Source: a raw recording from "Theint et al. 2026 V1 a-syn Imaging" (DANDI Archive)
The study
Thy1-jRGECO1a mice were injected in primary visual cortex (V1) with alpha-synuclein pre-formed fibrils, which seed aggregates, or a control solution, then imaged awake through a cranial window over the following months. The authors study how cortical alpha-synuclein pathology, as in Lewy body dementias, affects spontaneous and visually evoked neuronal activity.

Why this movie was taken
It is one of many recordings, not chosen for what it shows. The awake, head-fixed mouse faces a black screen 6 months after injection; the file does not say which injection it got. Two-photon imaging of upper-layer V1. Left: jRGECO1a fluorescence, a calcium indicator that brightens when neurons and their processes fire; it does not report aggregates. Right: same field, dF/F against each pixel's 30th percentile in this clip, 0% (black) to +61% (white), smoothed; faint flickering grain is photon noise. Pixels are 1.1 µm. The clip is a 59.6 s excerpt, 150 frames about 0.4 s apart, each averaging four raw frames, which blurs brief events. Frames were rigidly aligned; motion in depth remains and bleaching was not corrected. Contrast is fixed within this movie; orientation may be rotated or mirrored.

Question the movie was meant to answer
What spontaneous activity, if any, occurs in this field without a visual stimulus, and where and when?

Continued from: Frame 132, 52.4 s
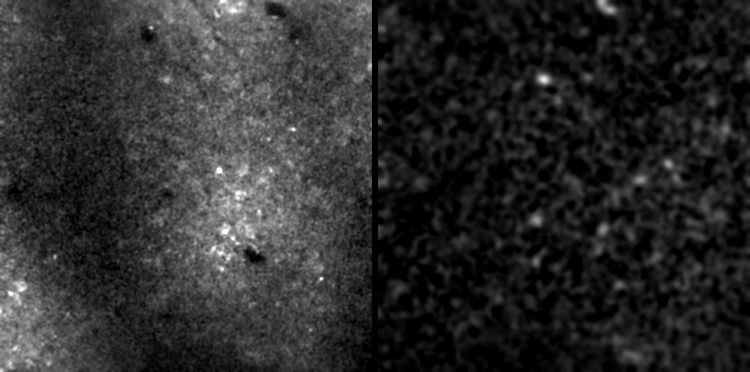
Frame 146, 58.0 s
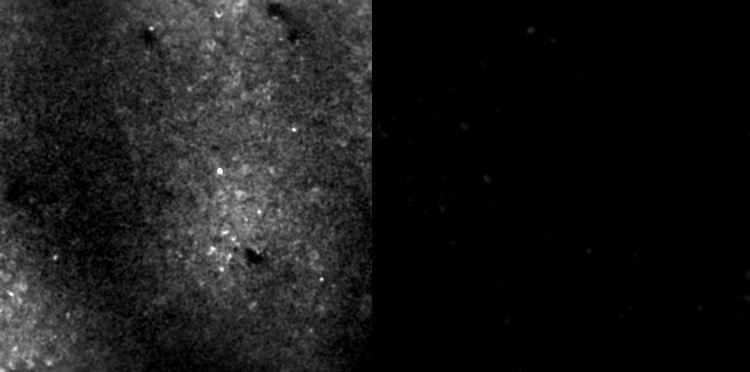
Brief bursts pass among separate neurons under a fluctuating neuropil signal, and then nearly the whole field dims at once. The upper-edge soma peaks at 52.8 s, and at 53.2 s two somata above and left of the central vessel brighten strongly, with a weaker one beside them and several right-side cells, so local shared input is possible. The neuropil peaks at 53.6 s. By 54.4 s these cells are quiet, and a soma left of the bright central punctum, at the site active at 16.0 s, saturates. The field is nearly silent at 54.8 s and only weak signals follow at 55.2 s. As the neuropil builds again, an upper-right cell fires strongly at 56.0 s, the lower-right soma of 21.2 and 24.8 s saturates at 56.4 s, and an upper-left cell bursts at 56.8 s and fades through 57.2 s.

The neuropil then falls to about 7% below baseline at 57.6 s and 12% below at 58.0 s, so that the dF/F signal, including its noise grain, is almost abolished. This resembles the 43.2 s dip. The fixed bright puncta stay in place and look, if anything, slightly brighter, which weaker light, greater absorption or lost focus would not give. A brief fall in calcium across the neuropil is therefore the likelier cause, perhaps with a change in arousal. The slight sharpening leaves a small depth shift possible, and weak firing beneath this dip is unresolved.

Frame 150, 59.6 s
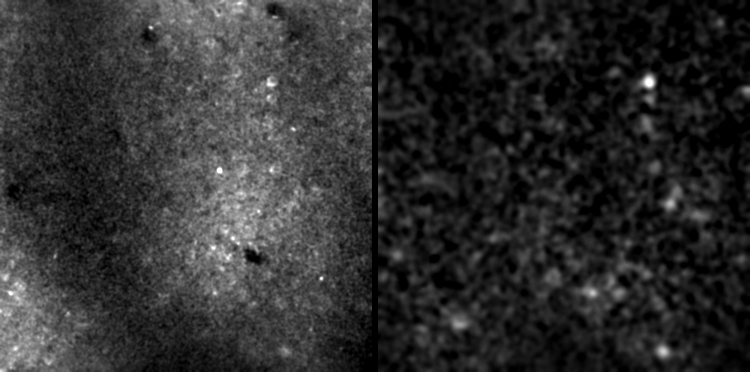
Neurons become detectable again as calcium returns to the neuropil after the field-wide dimming, and the clip ends with several separate cells firing. The background returns over about a second, faint at 58.4 s, first in the left half at 58.8 s and across the field by 59.2 s, reaching about 4% above baseline. Recovering synaptic drive is a likely cause. The fixed puncta dim somewhat and fine upper-field structures soften by the last frame, so a small depth shift probably accompanies the recovery.

Firing stands out against it. A lower-right soma brightens at 58.8 s and is gone one frame later, fitting a short burst. An upper-right soma appears at 59.2 s and fades by 59.6 s, when a different soma roughly 20 µm above it saturates, so neighbours fire in turn rather than one cell building up. A lower-left cell also strengthens. By then a different lower-right soma, a group right of centre and cells below the vessel are active too. The scattered sites and staggered onsets match the sparse, shifting activity seen throughout, without a travelling wave.

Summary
Pyramidal neurons in V1 excite one another through a dense neuropil, while inhibition and limited shared drive normally keep firing sparse. Spikes admit calcium, so jRGECO1a brightens in somata and more diffusely in dendrites and axons. Here, without patterned visual input, scattered neurons fired in brief bouts, mostly rising and fading within one or two 0.4 s frames. Some bursts came at low neuropil, as at 10.0 and 24.0 s; others accompanied broad neuropil rises, at 1.6, 24.8, 26.8, 46.8 and 51.2 s. The longest rise lasted about two seconds, from 35.2 to 37.2 s, and some rises were regional, mainly in the lower field at 14.0–14.8, 22.0 and 51.2 s. Lulls about 7–8% below baseline came at 10.4, 17.2 and 23.2 s, and the deepest, about 12–13% below, at 43.2 and 58.0 s. The fixed bright puncta did not dim in these lulls, as they would under weaker light, greater absorption or lost focus, so waning recurrent or arousal-related drive is the likelier cause. A small depth shift is likely at 36.0–37.6 s and in the last frame. Several separate cells were active again by 59.6 s.

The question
The movie answers much of it. Spontaneous activity clearly occurs: soma-sized dF/F rises appear across the field, which depth motion would not easily produce. The best evidence is at 9.2–10.0 s (right of centre, then also upper field), 21.2, 24.8 and 56.4 s (a repeating lower-right soma), 5.2, 24.0 and 34.8 s (another lower-right soma), 28.4–28.8 and 33.6 s (one upper-edge site), 36.8–37.2 s (right of centre, then beside the vessel), 38.8 and 44.4 s (central), 46.8 s (right edge) and 59.6 s (upper right). The neuropil rises and falls together across the field with no lag resolvable at 0.4 s, so I saw no travelling wave; neuropil in mouse V1 is known to be coherent over at least 200 µm (PMC5519560). The 0.4 s averaging prevents spike counts or fine tests of synchrony, and nothing here records arousal or movement. The movie cannot show an alpha-synuclein effect.

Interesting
1. Some sites fire repeatedly: the soma right of centre (9.2–10.0, 20.4, 21.6–22.4 s), one just below the bright central punctum (34.4, 44.4, 48.4–49.2, 51.6 s), and the two lower-right somata above. A separate neighbour below the punctum fired at 38.8 s. A more excitable or strongly driven subset is possible. I am fairly sure of recurrence, less of single-cell identity where somata touch. Traces from longer recordings, compared with shuffled data, would test it.

2. Somatic bursts favour moments of high neuropil signal but are not tied to them. Of 28 strong local bursts, 19 fell in the third of frames with the brightest field and 3 in the dimmest third, yet single cells also fired at low neuropil (10.0, 24.0 s). Shared drive probably raises the chance of firing while local input picks the cell; confidence is moderate, because light from the surrounding neuropil is only partly removed. Pupil and running measurements with faster imaging would test it.

3. Several sharp puncta, including the central one, stay bright while neurons fluctuate. They are probably lysosomal indicator: non-responsive jRGECO1a puncta colocalise with LAMP-1 in mouse V1 (PMC4846379), and lysosomal accumulation occurs in Thy1-jRGECO1a lines (PMC6181368). Persistence is certain; identity here is likely but untested, and whether age or synuclein pathology adds to it is a guess. LAMP1 and phospho-synuclein staining of the imaged tissue, compared with controls, would test this.

